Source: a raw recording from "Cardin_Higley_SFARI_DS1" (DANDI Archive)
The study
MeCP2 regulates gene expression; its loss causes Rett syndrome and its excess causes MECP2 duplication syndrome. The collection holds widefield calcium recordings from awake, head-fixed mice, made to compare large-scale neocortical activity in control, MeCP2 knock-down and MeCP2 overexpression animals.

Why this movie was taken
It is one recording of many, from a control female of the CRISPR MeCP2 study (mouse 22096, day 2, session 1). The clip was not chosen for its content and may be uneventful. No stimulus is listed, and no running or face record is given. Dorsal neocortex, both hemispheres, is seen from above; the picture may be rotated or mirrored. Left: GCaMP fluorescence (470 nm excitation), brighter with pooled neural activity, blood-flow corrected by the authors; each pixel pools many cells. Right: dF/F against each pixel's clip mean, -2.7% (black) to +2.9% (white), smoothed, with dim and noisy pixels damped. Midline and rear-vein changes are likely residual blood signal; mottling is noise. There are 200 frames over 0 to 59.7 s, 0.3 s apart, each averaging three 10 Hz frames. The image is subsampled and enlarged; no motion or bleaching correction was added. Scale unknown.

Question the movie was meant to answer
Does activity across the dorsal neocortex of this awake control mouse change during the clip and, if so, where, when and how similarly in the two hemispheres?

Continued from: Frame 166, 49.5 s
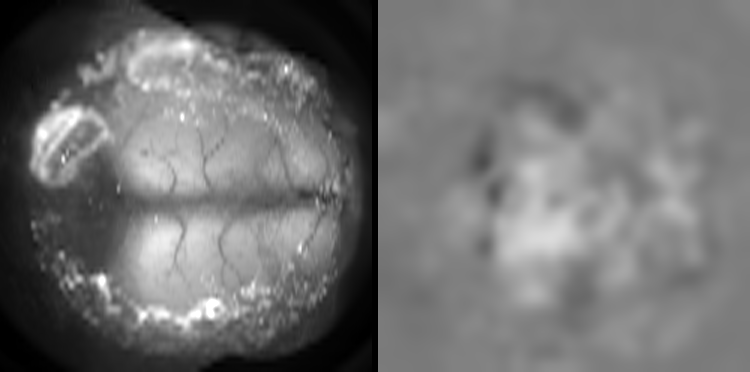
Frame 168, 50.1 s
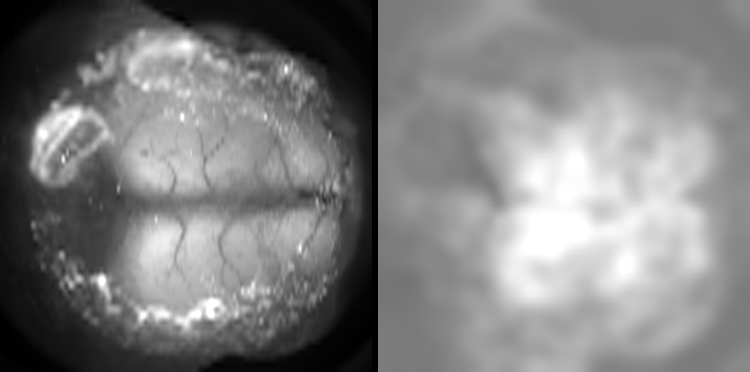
The cortex turns its lopsided posteromedial activity into a broad activation, now engaging back and front of both hemispheres together. By 49.8 s moderate activity has spread through central and medial frontal cortex, with one compact peak near the midline in the leading hemisphere. The steep step comes in the next 0.3 s: posteromedial GCaMP on that side, probably in retrosplenial and medial visual cortex, passes the dF/F ceiling over a large area, the opposite side reaches it in smaller patches, and medial frontal cortex, probably secondary motor, rises to about 2% on both sides.

Shared thalamic or neuromodulatory drive, perhaps an arousal shift, probably recruited the whole network after local or callosal excitation had begun to build on one side at the back. Frontolateral areas, probably lateral motor, join rather than dip, so front-back opposition is absent here. The asymmetry persists as the dark rear-edge spots fade, and the surface vessels stay fixed, so motion is an unlikely cause of it. A faint rise beyond the clear cortex, of about a tenth of a percent, suggests scattered light or a small shared brightness change, too weak to explain the patchy peaks.

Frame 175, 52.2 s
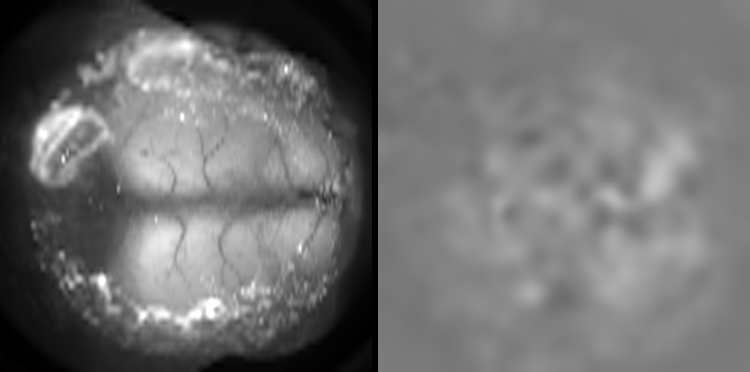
The cortex holds its network-wide activation for about a second, then lets both hemispheres settle toward baseline without a trough so far. From 50.1 to 51.0 s GCaMP barely eases: posteromedial and central cortex stays above 2%, with a ceiling-level focus in the leading hemisphere at 50.4 s and a more even pattern at 50.7 s. At 51.0 s back, centre and front brighten slightly together, with the strongest spots near the midline and in central-to-frontal cortex of the leading hemisphere. Shared thalamic or arousal-related drive was probably maintained or renewed before calcium had cleared, whereas the first episode collapsed within 0.6 s.

Activity drops sharply at 51.3 s, lingers near 1% and above to 51.9 s, then fades to patchy, mostly near-average levels by 52.2 s. A mild medial frontal patch remains in the hemisphere that lagged at the back, with only a fainter, diffuse rise opposite, so local input to motor cortex may outlast the shared drive there. The lack of a deep trough suggests that strong activation need not trigger immediate suppression, which weakens simple adaptation as a general explanation.

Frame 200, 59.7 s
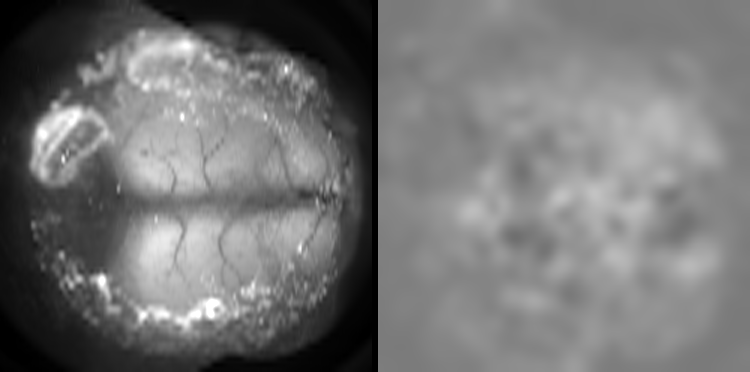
The cortex ends the clip in a quieter, more frontal mode, with one clear paired activation and no widespread trough. The medial frontal signal left at 52.2 s fades by 53.4 s, so any local input there was brief. From 54.3 s frontal cortex builds again: medial frontal areas, probably secondary motor, reach about 1.5% at 54.9 s, and the frontolateral pair, probably lateral motor, peaks at about 1.5 to 2% by 55.5 s with a milder central rise. At 55.8 s the lateral pair stands out because the medial frontal signal has faded around it. Shared thalamic or callosal drive probably recruited frontal cortex first as a whole and held its lateral part longer, perhaps around movement.

By 56.7 s the whole front, medial and lateral, has dropped about 1% below average on both sides while the back stays near its mean, a local suppression after a local activation. A medial frontal dip persists mainly in one hemisphere at 57.3 s and weakens later; inhibition or lost excitation could explain it, but residual blood signal near the veins is plausible. Mild scattered rises, near 1% in places, mark the last moments. Across the clip, timing is largely shared between hemispheres, while strength and extent often differ; arousal or movement remains an untested cause.

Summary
The dorsal neocortex works as linked regional networks. Thalamic, neuromodulatory and callosal inputs can recruit both hemispheres together, while local circuits shape strength and extent. GCaMP reports the pooled calcium that follows firing. The narrow, vein-rich end of the opening is probably frontal. From a modest quiet at 0.0 s, medial frontal cortex, probably secondary motor, rose from 6.0 s before posterior and central cortex activated abruptly at 7.5 s; all fell silent within a second, the front first. A posteromedial episode followed at 10.8 s, a broad one led by frontolateral cortex at 14.1 s, a frontal one at 18.0 s, and a posterior-central one at 24.9 s that became a lopsided posterolateral burst, probably in visual cortex, by 25.8 s. A deep trough followed at 27.9 s, then paired medial frontal activation at 30.3 s and posterior troughs at 31.5 and 35.1 s. A second lopsided burst came at 36.9–37.2 s, with suppression at 39.0 s and a front-to-back one from 40.5 s. A brief broad activation at 47.4 s preceded a network-wide plateau from 50.1 to 51.0 s, without a clear trough afterwards. Frontal cortex rose again at 54.9–55.8 s, dipped at 56.7 s, and activity was mildly raised in patches at 59.7 s. Shared, shifting drive is the likeliest explanation, but its source was not observed.

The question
Yes, activity changes repeatedly, and the movie answers this clearly for timing and broad location. Main activations appear at 7.5, 10.8, 14.1, 18.0, 24.9–26.1, 36.9, 47.4 and 50.1–51.0 s, with widespread troughs near 8.4, 12.3, 22.8, 27.9, 31.5, 35.1, 39.0 and 40.5–41.1 s. The hemispheres are very similar in time: matched regions correlate at about 0.84 to 0.95 with no lag at 0.3 s resolution, highest in central cortex and lowest in the posterolateral areas. They differ most in strength, as at 26.4 and 37.2 s, and in local dips such as 11.7 s (frontolateral) and 32.4 s (posterolateral). Saturation hides some peaks, area borders are unmapped, orientation is inferred from anatomy, and residual blood signal may contribute; no in-plane motion was evident. One control clip cannot show an effect of MeCP2 or a behavioural cause.

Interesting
1. Posterolateral bursts at 25.8 and 36.9–37.2 s were strongly lopsided despite broad shared recruitment. If these are visual areas, eye movements or unequal visual input could be responsible, because saccades bring direction-specific pulvinar input to mouse visual cortex (PMC9534749) and monocular visual cortex is less bilateral than most dorsal areas (PMC6510533). I am confident of the asymmetry but unsure of its cause. Filming both eyes and the whiskers, in light and darkness, would test it.

2. Frontolateral cortex often ran against posterior and medial cortex, dipping at 10.8, 24.9 and 48.0 s, yet joined at 14.1 and 50.1 s. It also separated from medial frontal cortex at 30.3 and 55.8 s. These may be lateral and secondary motor areas, with moderate confidence because veins lie nearby. Atlas alignment, motor mapping and a calcium-independent reference channel would help.

3. Suppression was not tied to preceding activation: troughs at 31.5 and 40.5 s lacked a strong local burst just before, while the strong 50.1–51.0 s activation led to none. It also started at different ends, at the front at 40.2 s and posterolaterally at 30.9 s. Withdrawn drive or inhibition may outweigh adaptation, with low to moderate confidence. Recording thalamic and interneuron activity with pupil size across many episodes would separate these.

